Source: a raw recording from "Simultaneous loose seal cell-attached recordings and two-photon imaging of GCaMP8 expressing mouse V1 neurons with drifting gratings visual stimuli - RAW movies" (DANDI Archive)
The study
Neurons in layer 2/3 of mouse primary visual cortex express a calcium sensor after AAV injection (synapsin promoter). In lightly anaesthetised mice, two-photon imaging is combined with a loose-seal pipette that records the action potentials of one neuron in the field, while full-field gratings drift before the opposite eye.

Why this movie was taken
It is one of many recordings made to test the jGCaMP8 sensors against electrically recorded spikes; it was not chosen for what it shows. Sensor: jGCaMP8f, brighter as calcium rises; depth about 70 µm. Top panel: fluorescence. Bottom: dF/F of the same field against each pixel's 25th percentile, -14.9% (black) to +89.5% (white). The recorded putative pyramidal neuron lies about 20% from the left and 51% from the top of each panel. Pixels 0.39 µm; 201 frames, 0-32.79 s, each averaging 20 raw frames (122 Hz), about 0.16 s, so faster changes are blurred. Smoothed; no motion or bleaching correction. Gratings: 270° 1.8-3.8 s, 360° 5.8-7.8, 270° 9.8-11.8 and 13.8-15.8, 135° 17.8-19.8, 90° 21.8-23.8, 180° 25.8-27.8, 90° 29.8-31.8. Spikes (count): 1.8 s (1), 4.5-5.0 (4), 17.7 (4), 24.3-24.5 (3), 25.1-25.4 (3), 28.2 (1), 29.0-29.6 (5).

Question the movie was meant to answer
How quickly and reliably does fluorescence report the recorded neuron's action potentials?

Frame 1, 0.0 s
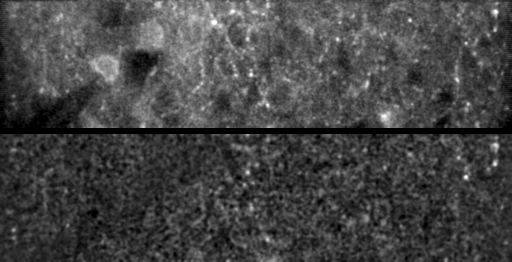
This is layer 2/3 of visual cortex about 70 µm down, where pyramidal somata sit in a felt of dendrites, axons and boutons. When a neuron spikes, voltage-gated channels admit calcium, which binds the calmodulin part of jGCaMP8f and brightens it; buffers and pumps then clear the calcium and the signal fades. The purified sensor lets go of calcium with a half-time of about 22 ms (PMC10234427), so fading in a neuron should mostly follow calcium clearance, and much of a single spike's signal could fit inside one averaged frame here. The pipette supplies true spike times, and the gratings provide visual drive that may or may not suit this cell.

The recorded neuron is silent now, its first spike still 1.8 s away. Its soma shows a brighter rim around a slightly dimmer centre, as expected for a sensor largely excluded from the nucleus, and its dF/F blends into the background: this glow is resting fluorescence, not activity. A dimmer labelled soma nearby is equally quiet. The dark wedge ending at the recorded cell is the recording pipette, which displaces labelled tissue; the dark patch on the cell's other side is probably a vessel, and other dark rounded gaps are likely unlabelled somata. Only scattered puncta, clearest near the field's far edge, exceed baseline, probably boutons or spines carrying ongoing activity before any grating.

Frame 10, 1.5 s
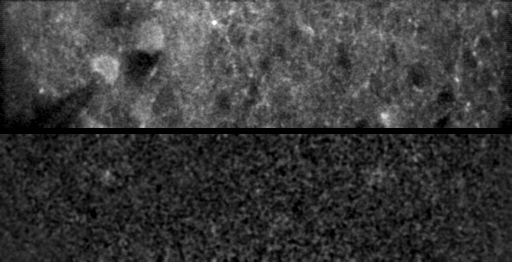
The surrounding network is settling from a brief bout of ongoing activity while the recorded neuron stays silent. Its soma shows no distinct rise in dF/F, matching the pipette's lack of spikes; the faint spot at 1.5 s lies in the neuropil beside it, not on the cell.

Early on, activity passes between different processes. The far-edge puncta lose most of their excess signal by 0.3 s, then a beaded process in mid-field and other puncta brighten at 0.3-0.5 s and fade by about 1 s. Varicosities along an axon filled with calcium by the same spikes would produce such a pattern; the field moves sideways by less than 0.1 µm meanwhile, though a small depth change cannot be excluded. A faint soma-sized patch in the lower middle is clearest at 0.7 s and largely gone by 1.0 s, perhaps a neighbour firing briefly. The felt between cells also dims by 1.5 s, probably as spontaneous input wanes before the grating.

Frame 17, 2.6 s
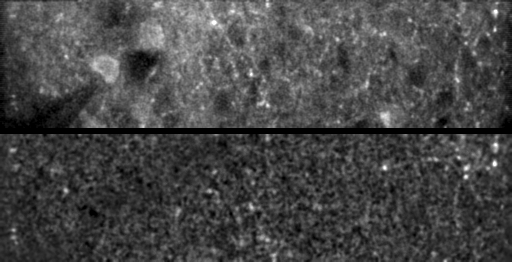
The first grating (270°) switches on at 1.8 s, and the clearest response comes from a neighbour rather than the recorded neuron. A cell cut by the field's lower margin starts to brighten at 2.1 s, flares across its whole visible soma at 2.3 s and is down to a faint haze by 2.5 s. This is probably a brief spike burst whose calcium is cleared quickly enough for jGCaMP8f to follow; one trial cannot show that the grating caused it.

The recorded neuron fires once at 1.8 s. No rise stands out by eye, but fluorescence averaged over the soma steps up by about 7% in that same frame, partly with the neuropil. The step is larger than spike-free fluctuations after partial correction for the neuropil, so a single spike probably leaves a small calcium signal that pixel noise hides.

From 2.3 s, and most strongly by 2.6 s, puncta and beaded chains brighten toward the far edge, as expected of boutons on axons driven during the stimulus. The field shifts sideways by less than 0.1 µm at this time, so movement is a weak explanation.

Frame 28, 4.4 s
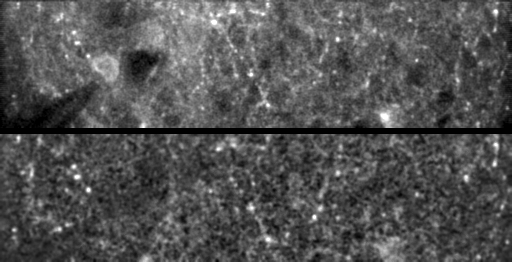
The neuropil passes through a lull and then becomes active again, while the recorded neuron stays silent. At 3.0 s, mid-grating, nearly all processes fall back toward baseline together, probably because shared synaptic input pauses: the field is not displaced then, although a brief depth change cannot be excluded. From about 3.1-3.3 s different fibres take over in turn: a beaded chain in upper mid-field, then far-edge puncta and a mid-field cluster, whose branching process stays visible through 4.4 s. The grating ends at 3.8 s, so this activity is not confined to the stimulus.

Three puncta in a row leading toward the recorded soma climb gradually from about 3 s and stand out by 4.4 s, before its next spikes. They could be boutons of a passing axon or parts of the cell's own dendrite. A soma-sized haze near the lower margin also strengthens, consistent with modest calcium entry in a neighbour.

The recorded soma shows no clear rise just before its 4.5 s spikes. Its look of ring or wedge varies from frame to frame without a trend, as noise in a small cell would, and says little about movement.

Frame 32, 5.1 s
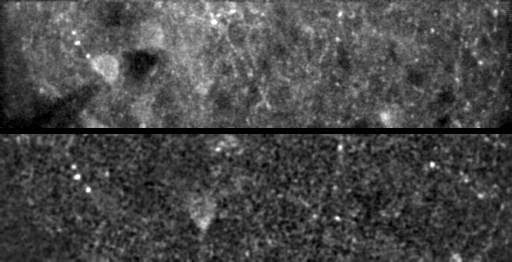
The recorded neuron fires four spikes between 4.5 and 5.0 s, and its calcium rises as a low plateau rather than a sharp peak. By eye there is only a faint, smooth dF/F haze, but fluorescence averaged over the soma climbs from about 4-7% to 14% above baseline by 4.6 s and stays there until 5.1 s. The neuropil around it falls meanwhile and its labelled neighbour stays flat, so this is calcium entry in the cell itself. The spikes are spread over half a second, so a fast sensor probably sheds much of each transient before the next.

Neighbours respond more clearly. A patch at the upper margin flares at 4.6 s and drops by 4.8 s, while the beaded line and branching process below it brighten together, then fade by 5.1 s; they may be one neuron's neurites sharing a burst. Next a teardrop-shaped soma with a tapering process emerges at 4.9 s and strengthens by 5.1 s, probably a pyramidal neuron accumulating calcium over several spikes.

The three puncta near the recorded soma were bright before its spikes and stay so, which argues against those spikes as their trigger; continued firing of a separate axon fits better.

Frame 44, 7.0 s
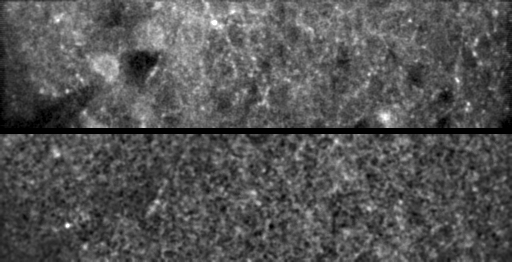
Two other neighbours fire strongly just after the 360° grating starts at 5.8 s, while the recorded neuron stays silent and its soma shows no new rise. At 5.9 s a soma beyond the recorded cell, at the upper margin, flares with short processes, one of them reaching toward the recorded soma along the row of three puncta; by 6.1 s it is a faint ring. A cell cut by the lower margin, next to the pipette, brightens in the same frame and peaks at 6.1 s, roughly doubling its fluorescence and saturating the dF/F scale together with a process running off to one side. A spike burst invading its dendrite would load both with calcium. By 6.4 s only a faint haze remains, so clearance is fast. One trial cannot tie either burst to the grating.

Before the grating, the teardrop-shaped neuron dips at 5.2 s, peaks around 5.4 s and is back near baseline by 5.7 s, as if it fired two bursts and stopped. The three puncta near the recorded soma fade by 6.1-6.2 s, too slowly to be simple jGCaMP8f decay after its last spike.

The neuropil is quiet at 6.2-6.4 s, then brightens diffusely by 7.0 s, probably from renewed synaptic and axonal activity.

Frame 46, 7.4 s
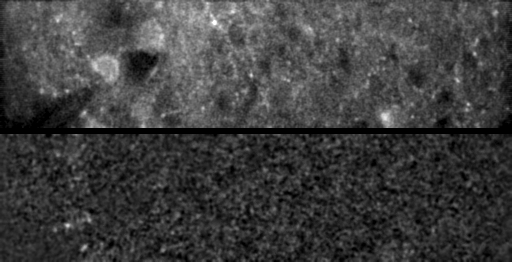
The neuropil dims across most of the field between 7.0 and 7.4 s, though the 360° grating runs until 7.8 s. A shared pause in synaptic input is the simplest reading: diffuse signal, fine puncta and the branching process in mid-field all weaken within about two frames, in raw fluorescence as well, as they must when the sensor itself dims. The tissue does slide sideways by about 0.2 µm between 6.4 and 7.2 s, but most of that shift comes while the neuropil is still brightening, so a depth change may contribute without explaining the drop.

The recorded neuron remains silent, and its soma shows neither a distinct dF/F rise nor a consistent change in how its rim compares with its centre.

Puncta beside it, near the pipette, stay bright as the rest dims, spreading into a short row by 7.2 s. They are elevated two seconds after its last spike, again pointing to another axon's boutons rather than its own firing.

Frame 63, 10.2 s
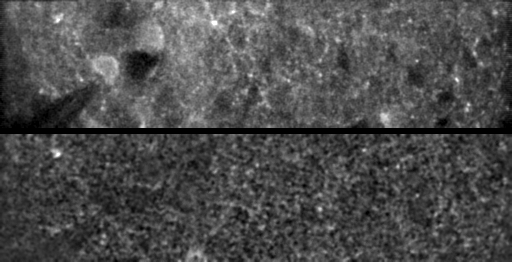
The network stays quiet through the blank interval, then becomes active again soon after the second 270° grating starts at 9.8 s. From 7.9 to 9.7 s the neuropil sits near baseline; by 10.2 s it brightens across most of the field, with beaded fibres and the mid-field branching process regaining contrast. Visually driven calcium entry into boutons and dendrites explains this best: puncta rose at a similar delay in the first 270° trial, and the field is displaced by less than 0.1 µm as the brightening begins.

A neighbour cut by the lower margin brightens at 10.0 s and shows a ring at 10.2 s, consistent with spiking that fills its cytoplasm with calcium while its nucleus excludes the sensor. It is the cell that flared at 2.3 s, so it has now fired early in both 270° gratings. A different cell there brightened faintly at 9.2 s, and a compact structure beyond the recorded soma was bright at 9.2 s, dim at 9.7 s and bright again at 10.2 s; these 9.2 s signals precede the grating.

The recorded neuron remains silent without a distinct somatic rise, so the neuropil increase does not noticeably contaminate its signal.

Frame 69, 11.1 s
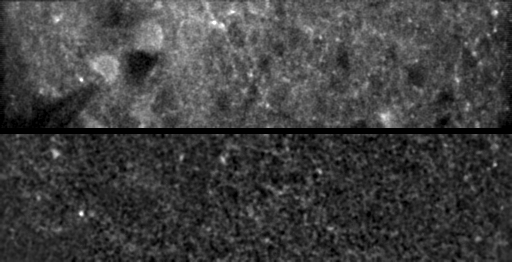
Separate fibres take brief turns while the 270° grating is still on, then most fall quiet by 11.1 s, so activity is not sustained through the stimulus. The ring-shaped neighbour at the lower margin holds its calcium through 10.3 s and is near baseline by 10.5 s, as expected once spiking stops and pumps clear the load.

In mid-field, the branching process and a beaded fibre above it brighten from 10.3 s. At 10.7 s a transverse chain lights up along its length, with only one bright spot left at 10.8 s. That probably reflects a short burst filling one axon's boutons, since movement would rarely pick out a single fibre. The oblique streak at 11.0 s, however, has a dark flank, which suggests a small sideways shift.

Far-edge puncta peak at about 10.7-11.0 s. One punctum near the recorded soma strengthens and outlasts them, yet that neuron is silent and its soma shows no distinct rise, so the punctum is probably another cell's bouton or refocused tissue.

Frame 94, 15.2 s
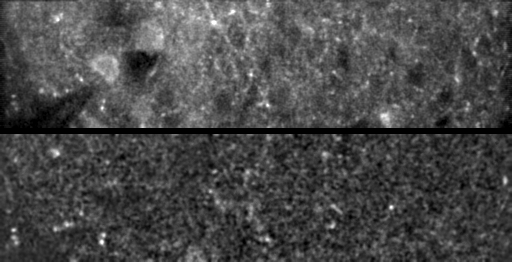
The network goes quiet between gratings and re-engages during the third 270° stimulus. Some processes, including a column of beads near the upper margin, are still raised as the previous grating ends at 11.8 s. From 12.5 to 13.9 s, nearly all the neuropil sits near baseline, probably because synaptic drive has waned. By 14.4-14.6 s, 0.6-0.8 s into the new grating, the same bead column brightens, as expected if one axon's boutons are recruited again; two occurrences cannot establish tuning. By 15.2 s it has weakened, and puncta beside the pipette, a short oblique process and mid-field clusters are bright instead. The field hardly moves meanwhile, so recruited fibres explain this better than refocusing. The lower-margin neighbour that fired in the first two 270° gratings brightens from 14.9 s.

The punctum near the recorded soma stays bright from the previous grating, through the whole lull and into this one, still well above baseline at 15.2 s. Such a plateau, about five seconds long, points to sustained local calcium or repeated firing of its axon rather than one brief burst.

The recorded neuron fires no spikes and its soma shows no distinct rise.

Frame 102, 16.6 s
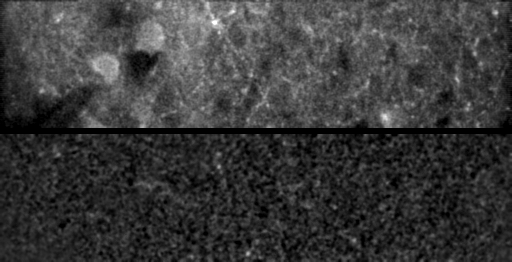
Several neighbours fire in brief, staggered turns around the end of the third 270° grating (15.8 s), then the network falls quiet. The cell at the lower margin, active in each 270° grating so far, peaks at 15.4 s, fades by 15.7 s and returns as a ring at 15.9 s, consistent with two spike bursts separated by rapid calcium clearance. A ring-shaped soma near the far edge lights up at 15.7 s and is only faint at 15.9 s, when a teardrop-shaped neuron near the upper margin flares together with the base of its process. That last cell is nearly gone by 16.1 s. These turns straddle the offset, so they may be ongoing activity or late visual responses.

At 16.2-16.4 s a beaded fibre and part of the mid-field branching process brighten. By 16.6 s almost all dF/F has faded, while the field keeps its position to within 0.1 µm, so falling calcium is the likelier cause.

The recorded neuron is silent. Its soma looks more evenly filled at 16.6 s than at 16.4 s without a dF/F rise; this appearance fluctuates from frame to frame and is not evidence of spiking.

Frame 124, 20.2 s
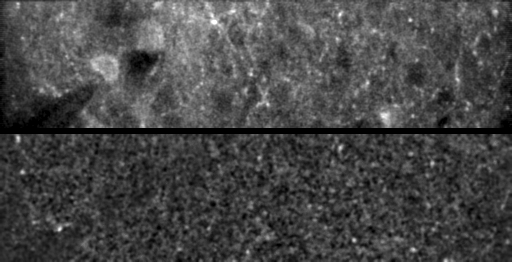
The recorded neuron fires its tightest burst so far, four spikes at about 17.7 s, and gives its clearest response so far. At 17.9 s the soma lights up as a ring, about 28% above baseline, together with a dendrite that can be followed for roughly 20 µm from the soma. Closely spaced spikes let calcium sum and invade the dendrite; the dimmer nucleus leaves the ring. The signal has halved by 18.0 s and is close to baseline by 18.4 s, so clearance takes only a few tenths of a second. Neither the labelled neighbour nor the neuropil rises with it. The three puncta bright at 4.4 s stay near baseline while this dendrite fills, so they are probably not part of it.

The spikes precede the 135° grating (17.8 s), so they were not evoked by it, although the fluorescence peaks just after onset. Separate puncta are already active at 17.2-17.7 s, including a beaded fibre toward the far edge and spots near the pipette, probably boutons carrying ongoing activity.

The neuropil lifts at 18.5 s. A neighbour in the far half shows a faint soma-sized patch at 18.9 s, a short oblique mid-field process is bright at 19.0 s and far-edge beads by 19.5 s. By 20.2 s, after the grating ends, other puncta brighten.

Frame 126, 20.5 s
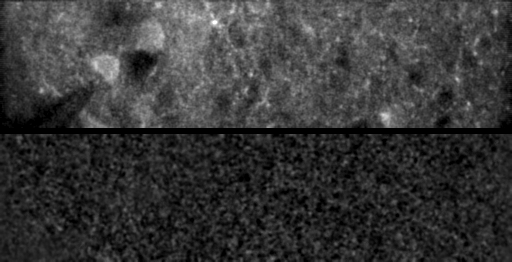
The local network falls quiet together during the blank interval after the 135° grating, and by 20.5 s almost nothing exceeds baseline. The puncta raised at 20.2 s, including the bright one beside the pipette, weaken by 20.3 s and are lost by 20.5 s. The mid-field branching process follows a different course: oblique parts of it stand out in dF/F at 20.3 s, then vanish within one frame. A brief calcium rise cleared at jGCaMP8f's speed could do this, and so could a small change in depth.

A pause in shared synaptic and axonal activity probably explains most of the drop. The field keeps its position to within 0.1 µm from 20.0 to 20.7 s, and the loss of contrast in raw fluorescence is what falling calcium in the fibres would itself produce. The recorded neuron is silent and its soma shows no distinct dF/F rise.

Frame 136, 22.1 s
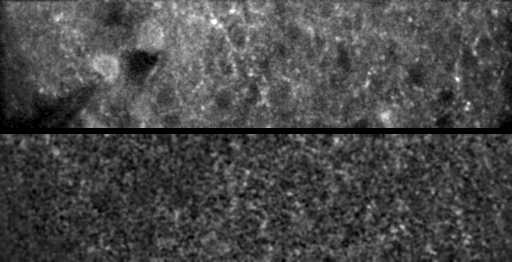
The local network leaves its lull and re-engages soon after the 90° grating starts at 21.8 s. Before that, activity is sparse: a few isolated puncta flicker, the neuropil lifts slightly at 21.3-21.5 s, and at 21.5-21.6 s a punctum near the lower margin and a short process toward the far edge brighten. Both have faded by 21.8 s, as expected of brief spontaneous firing in single axons or dendrites.

By 22.1 s the neuropil brightens diffusely across most of the field, with many puncta on top. Visually driven input could load boutons and dendrites together, and rises at a similar delay followed several earlier gratings. The field moves by no more than about 0.1 µm between 21.8 and 22.1 s, so refocusing is a weaker explanation for the beaded fibres that gain contrast in mid-field and toward the far edge.

The recorded neuron is silent and its soma shows no distinct dF/F rise, so the neuropil signal is again not mistaken for its spikes.

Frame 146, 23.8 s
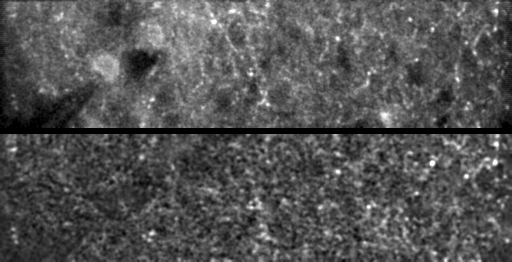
Activity passes between different neurites during the 90° grating, and the diffuse neuropil rise at 22.1 s is largely gone by 22.5 s. At 22.5 s a neighbour toward the far edge brightens as a soma-sized patch with a faint oblique process and is lost by 22.6 s, consistent with a brief burst cleared at jGCaMP8f's speed. A nearby punctum is bright at 22.5-22.6 s and gone by 23.0 s, and a mid-field cluster takes its turn at 23.3-23.4 s. At 23.1 s the lower-margin cell that fired in all three 270° gratings brightens again, after staying dark during the 360° and 135° ones. The 90° and 270° gratings share an orientation, so this cell may be orientation-tuned.

Far-edge puncta behave differently: they rise by 22.6 s and stay high to 23.8 s. Boutons of a repeatedly firing axon would hold calcium this way; a slow drift of about 0.1 µm may add a little.

At 23.8 s the neuropil lifts again, most in the far half, along with a winding process, without any matching movement. The recorded neuron remains silent and its soma shows no distinct rise before its spikes at 24.3 s, leaving a clean baseline.

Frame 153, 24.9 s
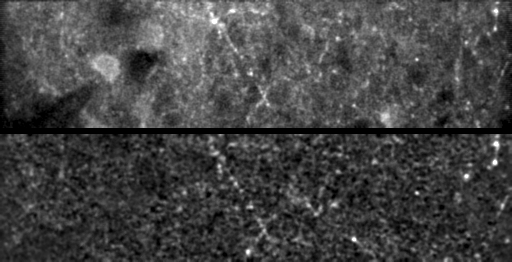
The recorded neuron gives another distinct somatic response. It fires three spikes at 24.3-24.5 s, with the 90° grating already off at 23.8 s, and at 24.6 s a smooth, soma-shaped dF/F patch appears, about 21% above baseline against 6% just before. It has more than half gone by 24.8 s and fully gone by 24.9 s. Calcium from closely spaced spikes probably summed, then was cleared within a few tenths of a second. Movement is a weaker explanation, because the neighbouring labelled soma shows no similar rise. The response is smaller than after the four tight spikes at 17.7 s, as expected if fewer spikes, slightly more spread, leave less calcium to sum, and its dendrite does not stand out this time.

The mid-field branching process and the beaded fibre above it follow a different course, strengthening from 24.3 s and remaining visible, though weaker, at 24.9 s, probably from other cells' activity. Meanwhile the diffuse neuropil signal falls, so the somatic rise is not simply neuropil contamination.

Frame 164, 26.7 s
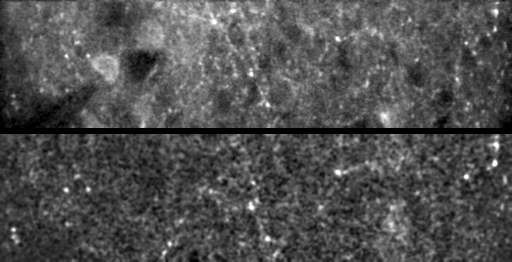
The recorded neuron responds again to three spikes at 25.1-25.4 s, during the blank before the 180° grating (25.8 s). Its soma brightens from 25.1 s, and at 25.2 s a smooth, soma-shaped dF/F patch stands about 21% above baseline. It fades more slowly than at 24.6 s, still about 15% at 25.6 s and near its surroundings by 25.7 s, as expected when spikes are spread over a third of a second. The neuropil is dim at 25.2 s, so it cannot account for the patch. A thin streak between the soma and the dark vessel at 25.2 s could be a neurite or the vessel's edge, as the field is sliding slightly.

The row of three puncta beside the soma climbs from 25.1 to 25.6 s, in step with this burst, but it stayed dim during the 17.7 s and 24.3 s bursts. That fits an axon sharing drive with the cell better than part of the cell itself.

During the grating, other fibres take over. A far-half punctum at 25.9 s gains a neighbour by 26.1 s and a connected process by 26.7 s, consistent with progressive calcium loading. A diffuse, soma-sized patch also appears in the far half at 26.7 s, perhaps a neighbour firing.

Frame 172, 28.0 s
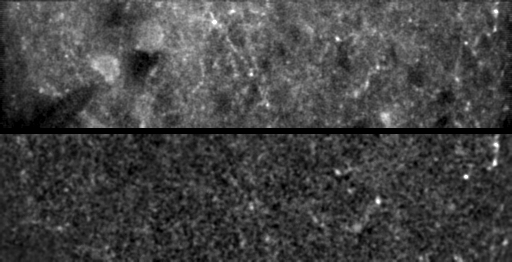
The network winds down in stages through the later part of the 180° grating, which ends at 27.8 s. The soma-sized patch in the far half shows a partial rim at 26.9 s, dips, returns as haze with one bright spot at 27.2 s, then is gone by 27.4 s. This supports a neighbour that fired in two short bursts and cleared its calcium after each. A short process lights up only at 26.9 s, as in a brief burst.

Other neurites fade more slowly: puncta beside the recorded soma are nearly lost by 27.2 s, the mid-field cluster weakens by 27.9 s, and the far-half process dims over about a second. This outlasts jGCaMP8f decay, so their firing probably tapers. The far-edge puncta barely change, staying high to 28.0 s. They had dropped to about a third of this level at 25.2-25.4 s and recovered, which favours an axon firing repeatedly over a lasting change of focus.

At 28.0 s, after the grating, a beaded fibre brightens, probably through renewed firing. The recorded neuron is silent without a distinct dF/F rise, leaving a clean baseline before its 28.2 s spike.

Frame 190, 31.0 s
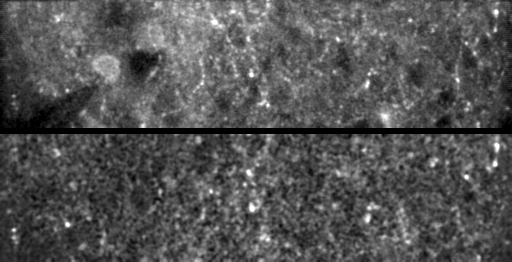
The recorded neuron responds again, during its five spikes at 29.0-29.6 s. Its soma starts to rise at 29.3 s, shows a soma-shaped dF/F patch at 29.5 s, peaks about 30% above baseline at 29.7 s and is back near its surroundings by about 30.0 s. Spread-out spikes probably sustained calcium entry until firing stopped. The lone 28.2 s spike leaves nothing visible by eye, but the averaged soma rises about 4% in that frame while the neuropil around it falls, probably a small single-spike signal.

Two neighbours fire just before that peak: a far-half cell flares at 29.2 s, with a process at its base, and fades by 29.5 s; a ring-shaped soma near the upper margin lights up at 29.3 s and is gone by 30.0 s. All three begin before the 29.8 s grating, suggesting shared ongoing drive.

The row of three puncta leading to the recorded soma is bright by 28.9 s, before this burst, as at 4.4 s, and fades by about 30 s. It stayed dark when four spikes filled the cell's dendrite at 17.9 s, so a passing axon or another cell's neurite is more likely than its own dendrite.

The neuropil stays quiet at 30.5 s, then mid-field beads and far-edge puncta brighten by 31.0 s, probably with late visual drive.

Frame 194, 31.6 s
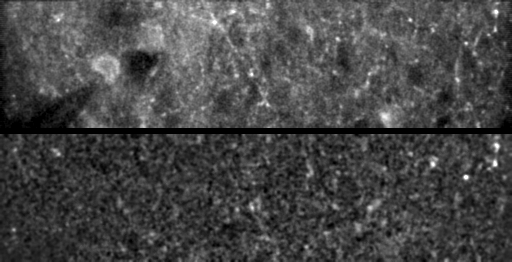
The network quietens before the 90° grating ends at 31.8 s, so activity again does not last through the stimulus. The diffuse neuropil signal falls first, while mid-field beads dim stepwise from 31.0 to 31.6 s. The field moves by less than 0.1 µm over this time, so falling calcium is the likelier cause.

Two neighbours probably fire briefly as the neuropil dims. A soma-sized patch in the far half appears at 31.2 s and is nearly gone by 31.3 s. At the lower margin a cell peaks at 31.3 s and is lost by 31.6 s; it is the cell that fired in every earlier 270° and 90° grating and in neither the 360°, 135° nor 180° one, which strengthens the case that it prefers this orientation. A short upper mid-field process then brightens. Far-edge puncta stay high; having been dim from 29.0 to 30.2 s, they look like boutons re-engaged during the grating.

The recorded neuron is silent without a distinct dF/F rise. The last bright punctum near it disappears by 31.2 s, well after its spikes stopped.

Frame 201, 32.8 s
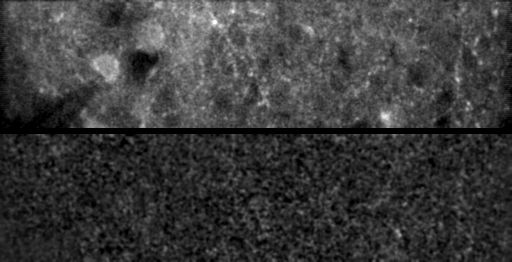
The local network falls almost silent after the last grating ends at 31.8 s. A small far-half cluster fades by 32.0 s, while mid-field beads brighten only around 32.1 s, consistent with a short burst in one or a few neurites, and are lost by 32.5 s. At 32.6 s a faint patch near the lower margin may be a weakly active neighbour.

The far-edge puncta stay high through 32.1 s, then fall together between 32.3 and 32.8 s, although the mid-field branching process and a thin process near that edge remain visible in raw fluorescence. Boutons whose axon stops firing would do this.

The recorded neuron is silent, without a dF/F rise. In this movie its distinct somatic responses accompanied four multi-spike groups (17.9, 24.6, 25.2 and 29.7 s), and four spikes spread over 4.5-5.0 s gave a low plateau. These signals were largely gone within about half a second of the last spike. Two single spikes left rises of only a few per cent, seen after averaging over the soma; frame averaging prevents judging the sensor's true speed.

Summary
Layer 2/3 neurons admit calcium when they spike, jGCaMP8f brightens as it binds that calcium, and buffers and pumps soon clear it. Here the recorded neuron's soma rose distinctly at 17.9, 24.6, 25.2 and 29.7 s, each time with a spike group, and was near baseline or its surroundings within about half a second. At 17.9 s, after four tight spikes, a dendrite filled too. Around it, dendrites, axons and boutons were active in turns rather than all together. Neighbouring somata flared briefly, for example at 2.3, 5.9, 6.1, 15.9 and 29.2 s. One at the lower margin fired in all five 270° and 90° gratings and in none of the other three. Mid-field and far-edge puncta rose during seven of the eight gratings, while the diffuse neuropil rose more variably and rarely stayed bright through them; both were also active in blanks (4.4 s). Much of the field was near baseline at 16.6, 20.5 and 32.8 s. The field slid sideways by less than 0.3 µm either way, mostly slowly and not in step with the neuropil, so activity explains most fast changes, although small depth changes cannot be excluded. The recorded neuron's visual tuning cannot be judged from so few spikes.

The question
Partly answered. Every multi-spike group raised somatic fluorescence: by about 28% above baseline after four tight spikes at 17.7 s, 21% after each group of three (24.3-24.5 and 25.1-25.4 s), 30% during five spikes at 29.0-29.6 s, and a 14% plateau for four spikes spread over 4.5-5.0 s. For brief bursts the peak came within a frame or two (0.2-0.3 s), and after the 17.7 and 24.3-24.5 s bursts the signal halved in about one frame. The single spikes at 1.8 and 28.2 s left nothing distinct by eye, but the averaged soma rose about 7% and 4% in those frames, beyond spike-free fluctuations after partial neuropil correction; two examples make this tentative. No comparable somatic rise occurred without spikes. True rise time cannot be judged at 0.16 s per frame.

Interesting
1. The lower-margin neighbour fired in all five 270° and 90° gratings (same orientation) and in none of the 360°, 135° or 180° ones. It is probably orientation-tuned. Confidence is moderate: a chance split this clean is about 1 in 56, and the cell was noticed after the fact. Test with many randomised repeats of all directions.

2. Apart from one spike at a grating's onset, the recorded neuron fired only in blanks, and two neighbours lit up at 29.2-29.3 s as its last burst began. This could mean suppression by these gratings, delayed offset responses, or shared ongoing drive. Confidence is low with so few bursts. Test with longer blanks and no-stimulus controls.

3. Three puncta in a row leading to the recorded soma were bright around 4.4 and 29.0 s, before most or all of the nearby spikes, yet stayed dark when its dendrite filled at 17.9 s. They probably belong to a passing axon or another neuron. Confidence is moderate. Test by filling the cell with dye through a whole-cell pipette and imaging at full rate.

